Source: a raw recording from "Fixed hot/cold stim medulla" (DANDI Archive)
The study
The authors image live larval zebrafish while the water flowing past them is warmed and cooled, and ask how medulla neurons represent hot and cold.

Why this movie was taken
It is one of many planes recorded one after another, each in its own run of the same roughly 18 min temperature sequence; it was not chosen for what it shows and may be uneventful. Fish 88, 6 days old, nac -/-, Elavl3-H2B:GCaMP6s; plane index 8, aimed at the medulla, though neighbouring regions may be included. Each small spot is a neuronal nucleus, brighter when its neuron is active. Single grey panel, 171 frames, each a 6.3 s average, 0-1068 s; 0.893 µm pixels. Water starts near 24.7 °C; main phases: cooling to 18.6 (28-77 s), stepwise warming to 33.5 (77-216 s), slow drift to 31.8 (to 318 s), cooling to 18.5 (to 413 s), cold hold (to 498 s), warming to 24.8 (498-540 s) and 32.2 (626-660 s), cooling to 25.6 (734-806 s) and 18.4 (868-921 s), then warming to 28.5 (970-1007 s), a dip to 25.2 (1051 s) and rewarming to 29.7. Averaging hides fast events; there is no motion or bleaching correction, fine speckle is noise, focus may drift, and orientation may be rotated or mirrored.

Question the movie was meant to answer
Does nuclear calcium fluorescence in this plane vary with water temperature, and if so, where and when?

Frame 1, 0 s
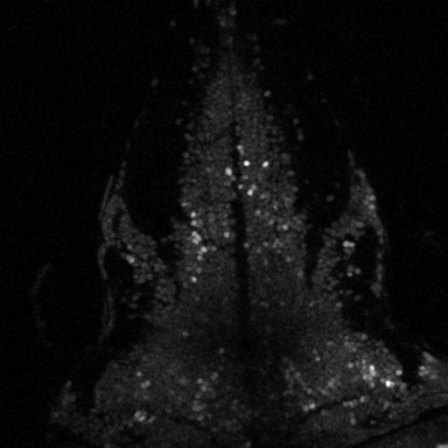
This is the hindbrain of a living 6-day-old zebrafish, probably running from the narrow medulla near the spinal cord into wider anterior hindbrain at the opposite end. Two columns of densely packed neuronal nuclei flank a dark midline with few nuclei, and dark neuropil, where neurons wire together, probably occupies some of the other nucleus-poor zones. The lateral lobes join the hindbrain at their anterior base and lie within its outer edge, so they are more likely lateral hindbrain wrapped around neuropil than ear tissue, though one plane cannot settle that.

From other work, skin-innervating sensory neurons of the trigeminal and dorsal root ganglia detect temperature and pass it to hindbrain circuits, which can separate heating from cooling and absolute level from rate of change, and help steer swimming. When a neuron fires, calcium enters its nucleus and brightens H2B:GCaMP6s, with a smoothed, seconds-long lag. Repeated warming and cooling will test which nuclei follow temperature reproducibly.

At about 24.7 °C, before the first cooling, most neurons are dim and a sparse minority are bright: beside the midline in the medulla, in a cluster within one hindbrain half, and in the lateral part of one anterior side. These may be spontaneously active, or may simply express more indicator. The left-right difference could partly reflect a tilted plane, so no thermal response can be claimed yet.

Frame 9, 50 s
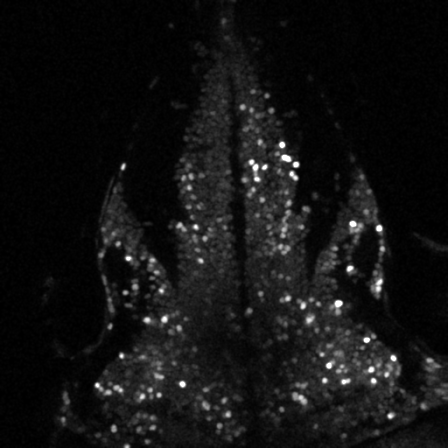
Cooling appears to recruit a widespread minority of hindbrain neurons. Before it, the fish is settling: many nuclei bright at 0 s dim by 19-25 s. The plane jumps after the first frame, which accounts for part of this, but several medulla cells go on fading once it is steady, probably as start-up activity ebbs. From about 31 s, just after the water begins to cool, scattered nuclei brighten in place, and by 44-50 s many are intense in both anterior lateral hindbrain regions, along the lateral medulla and around the lateral cavities. Neighbouring nuclei stay dim, so this is not a uniform effect of cold on the indicator or optics.

The rise over tens of seconds fits calcium accumulating in the nucleus during sustained firing, perhaps driven by sensory input reporting falling temperature. One medulla half responds more strongly, which could reflect tilt or lateralized motor activity. A small anterior cluster was already bright at 25 s and does not keep rising, so it may be spontaneous. One cooling cannot separate cold sensing from arousal or attempted swimming.

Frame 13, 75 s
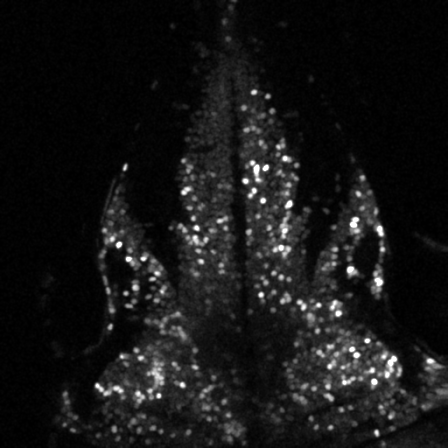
Recruitment keeps spreading as the water approaches its coldest point. More nuclei brighten in the anterior lateral hindbrain on both sides, and the quieter medulla half strengthens along its lateral margin, climbing over successive frames to a peak near 69 s. It runs about 10 s behind the other half, so the asymmetry at 50 s was partly one of timing, although this half is still weaker toward the spinal cord.

The population is not uniform. Many nuclei in the more active medulla half stay bright, while intense early ones on its lateral edge peak near 63 s and are already fading at 75 s, before cooling ends. Fading neurons may adapt or signal the rate of cooling, whereas persistent and late ones may follow the cold itself or integrate input slowly; nuclear calcium lag could also delay them. Several more anterior lateral nuclei switch on between 57 and 63 s while the surrounding tissue stays in place, so this step is probably real recruitment. Arousal remains possible, and the coming warming should show which nuclei switch off.

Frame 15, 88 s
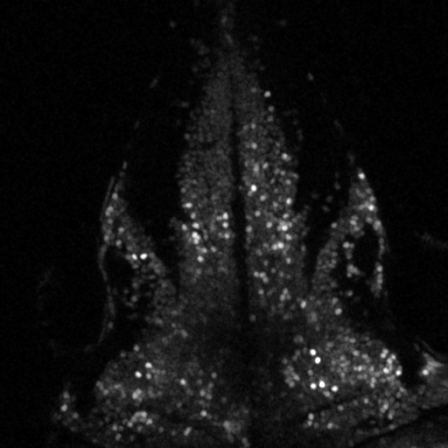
As cooling gives way to warming at about 77 s, much of the recruited population switches off. Nuclei dim slightly by 82 s and strongly by 88 s along both lateral medulla margins, around the lateral cavities and in the anterior lateral hindbrain. The medulla's faint background nuclei stay about as bright, so a general loss of signal is unlikely. These neurons probably lose excitatory drive, and nuclear calcium then clears over seconds. Because the water should still be well below 24.7 °C, this early decline suggests sensitivity to falling temperature or to the deepest cold, rather than to cool water in general; waning arousal could contribute.

Groups near the middle of the medulla's length, on both sides of the midline, stay relatively bright, perhaps holding a longer-lasting signal. Several anterior lateral nuclei, most of them on one side, become intense between 82 and 88 s. They are candidate warming-activated neurons, but local tissue texture also changes, so a small focus shift could have revealed them.

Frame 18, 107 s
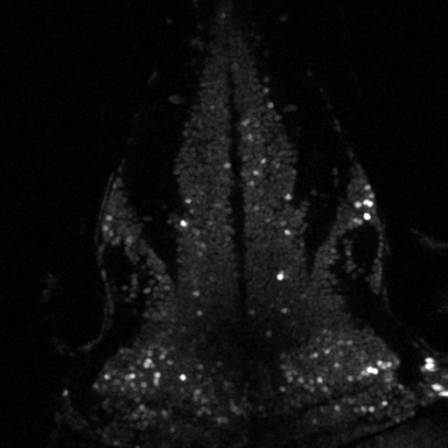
As the water warms, the hindbrain trades its broad cold-phase activity for a much sparser set of active neurons. The mid-medulla groups that were still bright at 88 s fade by 94-101 s on both sides, so their signal outlasts cooling by only about 20 s, consistent with falling drive plus slow nuclear calcium clearance.

Meanwhile, a few nuclei climb over successive frames: a tight cluster in the lateral part of one anterior side from 94 s, several at the tip of the lateral lobe on the same side, and cells just outside the brain there by 101-107 s. These outer cells probably belong to a cranial sensory ganglion, possibly trigeminal, which would suit warmth-sensing input. One isolated medulla nucleus also rises.

The more medial anterior nuclei I flagged at 88 s fade by 101 s, so they are weaker candidates for sustained warming responses. Tissue texture shifts by 107 s, so slight focus drift may explain some appearances, and repeated warming must confirm the rest.

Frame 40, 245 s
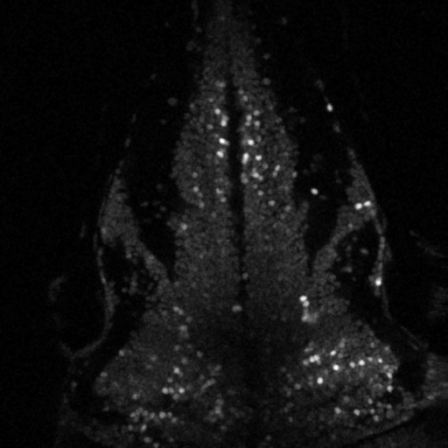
Medulla neurons beside the midline switch on with the stronger warming steps rather than growing steadily. The water climbs unevenly: it slips from 25.1 to 24.0 °C until 136 s, rises to 30.8 by 160 s, falls back to 28.5 by 194 s, then reaches 33.5 by 216 s. Columns on both sides of the midline appear at 157-163 s, persist to about 182 s, thin by 201 s after the water slips back, and return by 214 s. This fits a warmth signal, although slight focus changes accompany each step.

Two abrupt events interrupt this. At 126 s mid-medulla, lateral-lobe and anterior lateral nuclei brighten together on both sides within one frame and mostly fade by 145 s, perhaps a movement or a response to the slight cooling. At 220 s, just after the steepest heating, dozens of neurons pack one half of the caudal medulla, with far fewer opposite. About half their signal is gone by 226 s although the tissue matches closely, so the decline is real. By 245 s smaller columns remain on both sides, still in hot water. The one-sided surge probably reflects a turn or struggle provoked by heat.

A pair of lateral-lobe nuclei is bright in most of these frames, so it may be tonically active or rich in indicator. The outer ganglion cells are dim by 245 s, weakening them as reporters of absolute warmth; drift could contribute.

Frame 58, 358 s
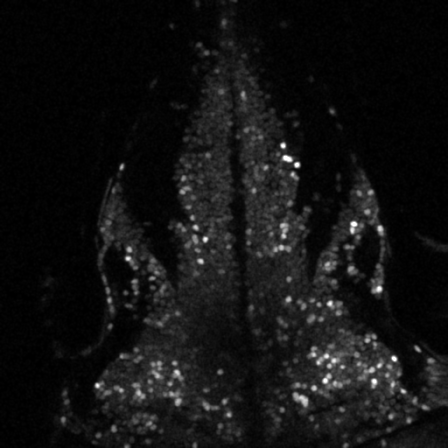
Cooling again recruits a large hindbrain population, now from a hot start. During the slow drift from 245 to 302 s, columns beside the medullary midline stay moderately active. They weaken by 320 s, as cooling starts, and have largely faded by 339 s, making them candidate warmth-driven neurons. At 339 s a few lateral-margin and mid-medulla nuclei brighten, and by 358 s many more are intense along both medulla margins, around the lateral cavities and in both anterior lateral regions.

This resembles the first cooling, but if the ramp is roughly even, the water is still near 26 °C. Falling temperature therefore explains recruitment better than absolute cold, although arousal or swimming could contribute. Tissue outlines also change by 358 s, so a focus shift may reveal some nuclei, but the rise had begun at 339 s.

The lateral-lobe pair I called steadily bright fades at 283 s and returns at 302 s, so its signal is not constant and may depend on focus.

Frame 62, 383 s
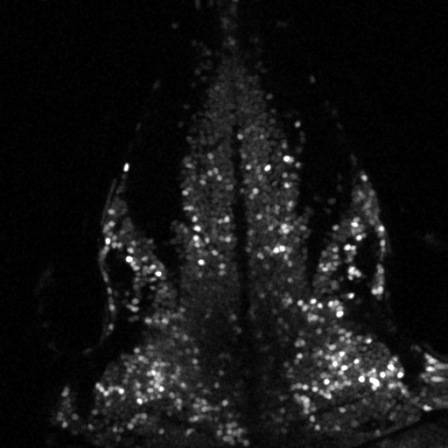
The falling temperature keeps recruiting hindbrain neurons, now in a sequence rather than all at once. Nuclei bright at 358 s in both anterior lateral regions are joined step by step by neighbours, especially toward the lateral edge from 371 s. Nuclei around both lateral cavities also climb, and by 377-383 s scattered mid-medulla nuclei, some close to the midline, switch on bilaterally. This staggered order fits neurons with different cold thresholds or integration times, or activity spreading from sensory to motor circuits.

Some early responders decline: the tight group on one lateral medulla margin loses most of its bright members by 383 s, although cooling continues. As in the first cooling, this suggests adaptation or a narrow preferred temperature range.

Elongated structures just outside the brain beside one anterior lobe brighten steadily too. They could be cranial ganglion cells, but their identity is uncertain. Medulla outlines shift by 383 s, so focus drift may contribute, particularly to the late appearances and fading.

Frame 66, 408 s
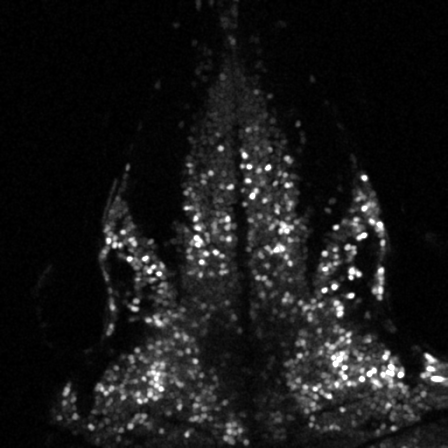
The hindbrain response deepens as cooling nears its end, and it now reaches further toward the midline. Mid-medulla nuclei on both sides brighten over successive frames, and by 402-408 s a string of intense nuclei lines the midline in one medulla half, with few matching cells opposite. Anterior lateral neurons on that same side also intensify, as do the elongated structures outside the brain.

Because these cells join late, they may have colder thresholds, integrate input slowly, or belong to motor circuits downstream. The midline string builds over several frames from 396 s with no sudden displacement of the brain, which favours progressive recruitment over a single movement. The plane does creep to a slightly different depth across the whole cooling, so some cells may have drifted into focus. Two nuclei beside one lateral cavity brighten progressively from 390 to 402 s, which also favours real activity.

Turnover continues: a row where one cavity region meets the anterior hindbrain dims, as does a bright cell at the opposite lobe's tip. The coming cold hold should separate neurons tracking falling temperature from those tracking cold itself.

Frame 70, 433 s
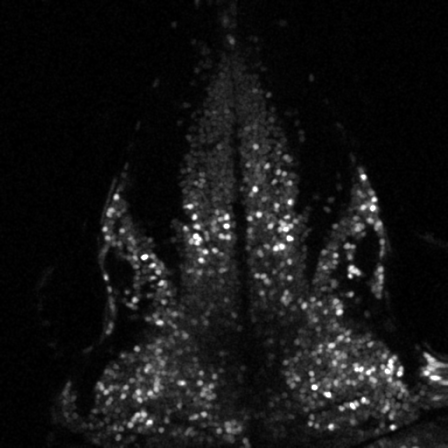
Once the temperature stops falling, much of the recruited hindbrain population loses its drive even though the water stays near 18.5 °C. From 415 to 433 s the midline string in one medulla half fades stepwise, as do many nuclei around the cavities and the intense cluster in the anterior lateral hindbrain on that side. After the first cooling, rewarming could have switched such cells off. Here they decline without it, so they more likely signal falling temperature or adapt to steady cold, with nuclear calcium clearing slowly; waning arousal could also contribute.

Other neurons persist: mid-medulla groups on both sides and a tight cluster beside one cavity remain bright, making them candidates for sustained cold signals. The mid-medulla groups also outlasted the first cooling, so slow decay is still possible.

A short row in the most anterior tissue stands out by 427-433 s, but texture there changes too, so slight focus drift may have revealed it. The gradual fading elsewhere is stronger evidence.

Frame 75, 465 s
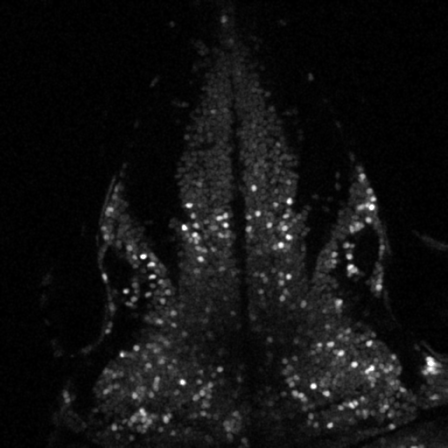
The steady cold now separates a fading majority of hindbrain neurons from a smaller group that holds its signal. Water has stayed near 18.5 °C for about 50 s, yet mid-medulla groups on both sides of the midline keep many bright members, with roughly three quarters of their peak signal, as does the cluster beside one cavity, though both thin out or soften. After the first cooling, the mid-medulla signal lasted only about 20 s into rewarming, so this longer persistence favours ongoing cold-driven firing over slow calcium clearance alone, though lasting arousal is not excluded.

Scattered nuclei nearer the spinal cord and around the cavities keep dimming while the medulla's faint background holds, consistent with adaptation or loss of a falling-temperature signal. The lateral-edge group in one anterior region weakens over successive frames with the tissue around it in place, so this too looks like declining activity. The plane creeps slowly through the hold, which may add to the losses.

The most anterior row thins but keeps some bright members, making it a candidate for sustained activity, or simply rich in indicator.

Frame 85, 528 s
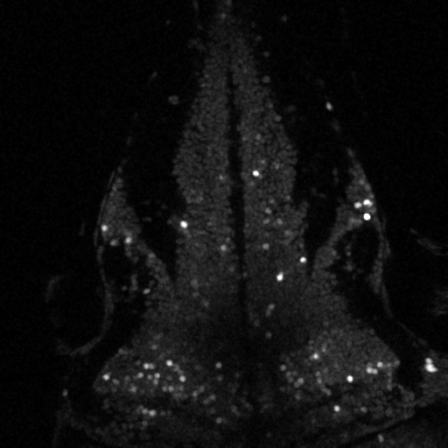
Steady cold holds the mid-medulla signal only partly, and rewarming then removes what remains. Groups on both sides of the midline decline gradually through the hold: at 465 s most of their nuclei keep over half their peak signal, but by 496 s only about two in five do. The cluster beside one cavity softens too. Warming begins at 498 s, the remaining signal weakens from 509 s, and almost all of it is gone by 528 s. These neurons probably combine a slowly adapting cold signal with loss of drive, or active suppression, on warming. They fall silent while the water, about 23 °C, is still below the starting temperature. Waning arousal remains possible.

The most anterior row also weakens as warming proceeds, so high indicator expression alone is unlikely. One mid-medulla nucleus at the lateral margin stays bright throughout.

A few anterior lateral nuclei on one side brighten at 509 s but fade again, and several isolated medulla nuclei stand out by 528 s. These could be warming-activated, but the plane changes after 515 s, so a focus shift may have revealed them and exaggerated the final losses. The fading at 509-515 s, before that change, is stronger evidence.

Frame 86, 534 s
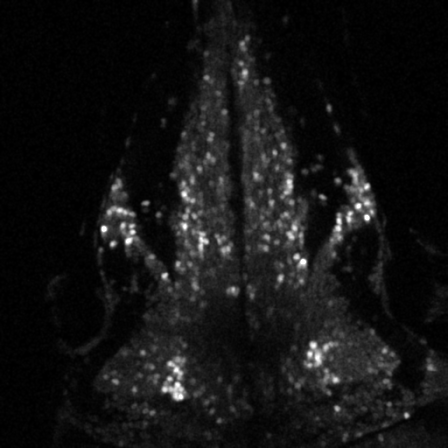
A large part of the hindbrain becomes active almost together, within one 6.3 s average, and the fish appears to move as it happens. Nuclei brighten along both lateral medulla margins, through the mid-medulla and in the lobes beside both cavities, while matching tight clusters appear in the two anterior lateral regions. One side of the narrow caudal medulla also gains a group near the midline. Medulla nuclei are smeared along the body axis in this frame only, as expected if the brain moved during the average.

Water is near 24 °C and still warming, but such a synchronous onset, late in the ramp, differs from the staggered recruitment during cooling. It probably reflects a swim attempt, struggle or arousal, perhaps triggered by warming; its mostly bilateral pattern contrasts with the one-sided surge at 220 s.

The optical plane moves too: bright anterior lateral nuclei and the cluster outside the brain dim or vanish, and tissue outlines change. Some apparent recruits may therefore be already active cells brought into focus, so this single step is weak evidence for warmth tuning. Gradual decay over the next frames would favour a real burst.

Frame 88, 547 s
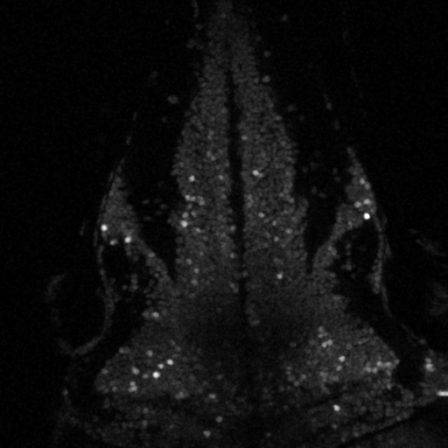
The widespread burst ends about as abruptly as it began, leaving the hindbrain nearly quiet as warming stops near 24.8 °C. At 540 s neurons are still intense along both medulla margins, through the mid-medulla and in both lateral lobes, but by 547 s most are dim while the faint background nuclei remain clearly visible.

Medulla neurons lose roughly 85% of their added signal in one 6.3 s step. That is fast but possible if firing stopped almost at once and the indicator cleared over about 3 s; for comparison, a zebrafish study using nuclear GCaMP8s modelled its response with a 2.4 s decay (PMC12963418). The brain is not displaced between 540 and 547 s, and several lateral-lobe nuclei stay bright in place while their neighbours fade, so most of the collapse is probably real switching-off. The larger change of plane came earlier, around 534 s, when the tight anterior clusters appeared; they resolve into looser groups at 540 s and then a few scattered nuclei.

Probably the fish moved, activating many medulla neurons at once, and then went still. A brief, synchronized event of this kind says little about steady warmth tuning, although the warming may have provoked it.

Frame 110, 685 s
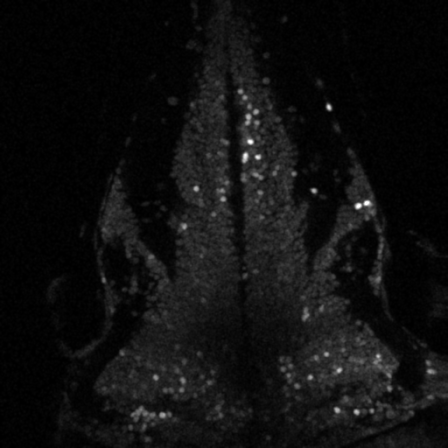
Renewed heating drives medulla neurons close to the midline, most strongly just as the ramp ends. The column is sparse at 641 s, appears by 653-660 s and surges in one medulla half at 666 s, when about 19 cells are intense with few matching cells opposite, in tissue matching the frames on either side. It then thins to about a dozen by 685 s while the water stays near 32 °C. Peaking at the end of heating and then declining fits a heating-related or motor response with a weaker sustained part, rather than a plain readout of warmth.

The columns do not need heating, however. At 603 s, in steady 25 °C water, a column in the other medulla half becomes active for about one frame. Spontaneous, lateralized activity therefore occurs here too, perhaps linked to turning.

An anterior lateral cluster on one side builds from 572 s to about 584 s at steady temperature, then is lost by 641 s, perhaps suppressed by warming or simply ending spontaneous activity; tissue outlines differ moderately between those times, so focus may contribute. Cells outside the brain are brightest at 653-660 s and dim afterwards, a possible heating-rate signal, but focus contributes there as well.

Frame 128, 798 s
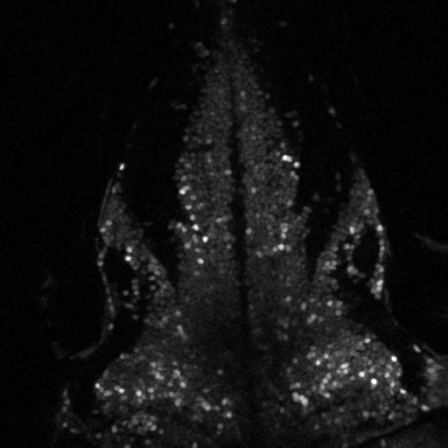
Falling temperature again recruits the broad hindbrain population, more weakly and without reaching cold: water is near 26 °C at 798 s, still above its starting level. This third repeat, the second from a warm start, strengthens sensitivity to cooling over absolute cold. Recruitment is staggered, with scattered medulla and cavity-wall nuclei brightening by 760-779 s. By 798 s more are intense along both medulla margins, around the cavities and in both anterior lateral regions, slightly fewer than at the same temperature during the faster ramp at 358 s. The plane also shifts between 779 and 798 s, exaggerating the last steps.

The midline warm-phase neurons do the opposite. The half that was quiet at 685 s becomes active by 704-722 s while the water stays warm, so the column is bilateral, and the earlier asymmetry was partly timing, perhaps alternating turn-related activity. It weakens at 741-748 s, within about 15 s of cooling starting and while the tissue looks unchanged; the other half fades more slowly and both are largely gone by 779 s. As during the earlier cooling, this supports a warmth signal or suppression by cooling.

Medial anterior lateral clusters brighten by 704-722 s, before cooling, so those cells are not purely cooling-driven.

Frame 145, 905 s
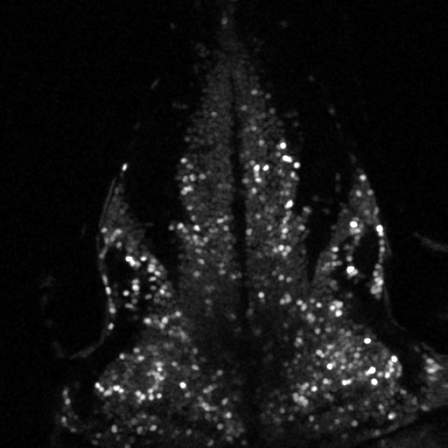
The fourth cooling recruits the hindbrain again, and the pause before it helps separate change from level. As the water drifts slowly from 25.6 to 24.2 °C after 806 s, neurons along both medulla margins, around the cavities and in both anterior lateral regions fade progressively, still active at 817-823 s but mostly quiet by 854 s. This again fits adaptation or loss of a falling-temperature signal, since the water is still getting slightly colder. As faster cooling resumes at 868 s, many brighten by 886 s and are intense by 905 s, on both sides but more strongly in one medulla half. The response exceeds that at 798 s, but this ramp is both faster and colder, so either could explain it. Similar tissue at 867 and 905 s argues against focus alone.

Mid-medulla groups peak near 823 s, after the faster cooling ends, then fall to about 40% of that peak by 861-867 s. Their activity near 25 °C weakens my idea that they respond only to deep cold; they may report cooling relative to recent temperature, integrate it slowly, or follow the slow drift. A few medulla and anterior lateral nuclei brighten by 854-867 s, before cooling resumes, so spontaneous activity or arousal contributes.

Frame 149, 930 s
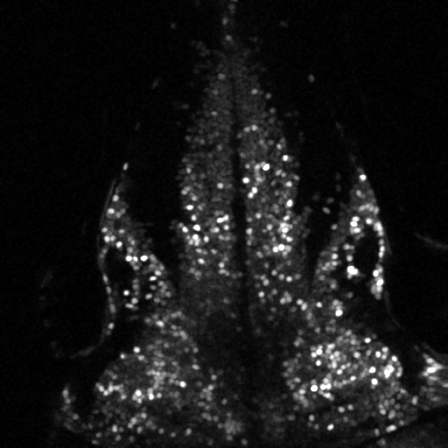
The hindbrain's cooling response moves inward from its early lateral responders to the mid-medulla as the water reaches about 18.4 °C. Groups on both sides of the midline brighten stepwise from 911 s and are still strong or rising at 930 s, after cooling should have ended. These groups also joined late and outlasted cooling at the earlier deep cold. That repeat supports a colder threshold or slow integration, though nuclear calcium lag alone could carry a rise over these few seconds.

Meanwhile, the intense nuclei on one lateral medulla margin fade from about 917 s, before the ramp finishes. Such early fading recurs across coolings and fits adaptation or a narrow preferred temperature range.

One anterior lateral region keeps recruiting densely, and the elongated structures outside the brain beside it brighten too, whereas the opposite region changes little. Nuclei at one lateral lobe's tip appear mostly between 917 and 924 s while the surrounding tissue keeps its position and texture, so they are probably real, late recruits. Arousal or attempted swimming could still contribute.

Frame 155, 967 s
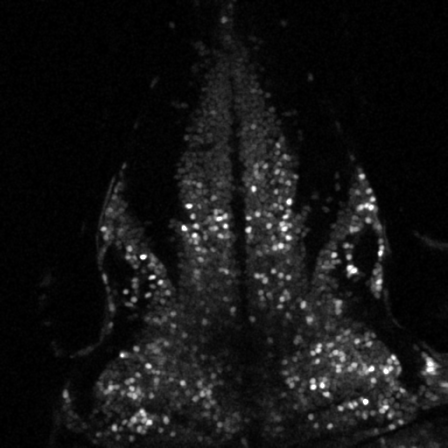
Steady cold again splits the recruited hindbrain population into neurons that lose their signal and neurons that hold it, repeating the earlier cold hold. With water near 18.4 °C, nuclei toward the spinal cord, around both cavities and in the denser anterior lateral region dim unevenly from 936 s and are clearly sparser by 967 s. These probably adapt or lose falling-temperature drive. Mid-medulla groups on both sides of the midline and the tight cluster beside one cavity keep many bright members about 45 s after cooling ended. Their second persistence strengthens the case for a sustained cold signal, although lasting arousal could mimic it.

The fading is not smooth: at 955 s medulla neurons brighten together on both sides, including the caudal column of one half, then dim by 961-967 s. The tissue keeps its position and texture through this step, so it is a real burst, probably arousal or a brief swim attempt at constant temperature. A compact anterior cluster that appears at the same step and stays bright is therefore more likely newly active than newly in focus. Bursts like this mean that some cold-phase activity is not set by temperature alone.

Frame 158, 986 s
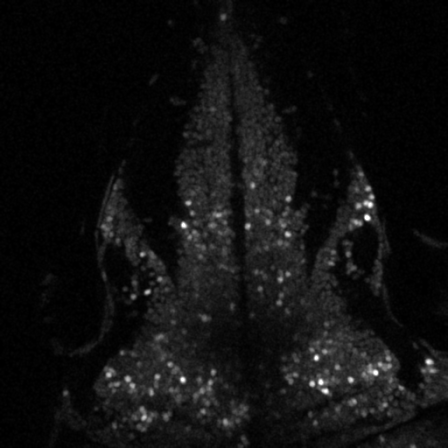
Rewarming withdraws drive from the sustained-cold neurons, repeating what happened after the earlier hold. Warming starts near 970 s, slowly at first. The mid-medulla groups on both sides of the midline and the tight cluster beside one cavity are still bright at 974 s, dim by 980 s, when the water has reached only about 19.4 °C, and largely fade by 986 s. Faint background nuclei and tissue outlines change little, so a focus shift is unlikely to explain this.

At 986 s the water is near 21.5 °C, yet the mid-medulla groups have sunk to about the moderate level they showed near 25 °C after the third cooling. They are therefore more active at a given temperature after cooling than during rewarming, the reverse of what nuclear calcium lag would produce. They probably report cold relative to recent temperature, or are suppressed by warming, rather than following a fixed cold threshold; waning arousal could still contribute.

Anterior lateral neurons also thin out, but a few medial ones stay bright. Others brighten by 986 s: some near the anterior midline on one side, and one in a lateral lobe from 980 s. They are tentative warming-activated candidates. One lateral-margin mid-medulla nucleus again stays bright, as during the earlier rewarming, so it is probably not cold-driven.

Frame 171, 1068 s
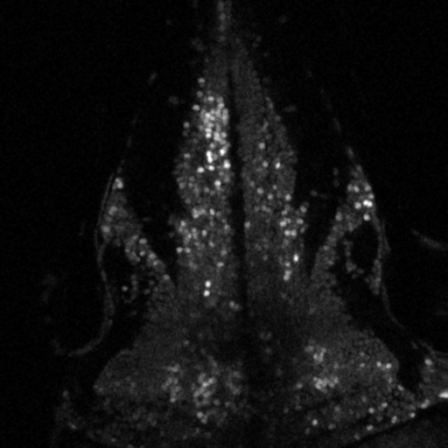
Warmth again engages medulla neurons close to the midline, but brief, body-wide bursts now interrupt the pattern. At 1005 s, as the ramp nears 28 °C, nuclei light up together along both medulla margins, through the mid-medulla and in both lobes, then are nearly gone by 1012 s. Like the burst at 534 s, this is probably a swim attempt or arousal late in warming. A column in one caudal medulla half stays active afterwards and strengthens to 1030 s, while the anterior lateral regions and lobes fall quiet.

The column collapses by 1037 s as the water begins to dip, when it is still near 27 °C. A modest rise in mid-medulla and anterior lateral neurons follows by 1043 s. This small reversal repeats the opposing pattern: sensitivity to falling temperature in one population, a warmth signal or suppression by cooling in the other.

Nuclei brighten widely on both sides at 1056 s, just after rewarming begins, and are smeared along the body axis, so the fish probably moved. The column surges to its strongest at 1068 s, with mid-medulla cells active too; its one-sidedness suggests a turn or arousal, and focus shifts exaggerate these steps.

The lateral-margin nucleus I called probably not cold-driven fades by 1030 s, so its tuning is unresolved. Overall, fluorescence here varies with temperature, most reproducibly during cooling, but behaviour and focus remain confounds.

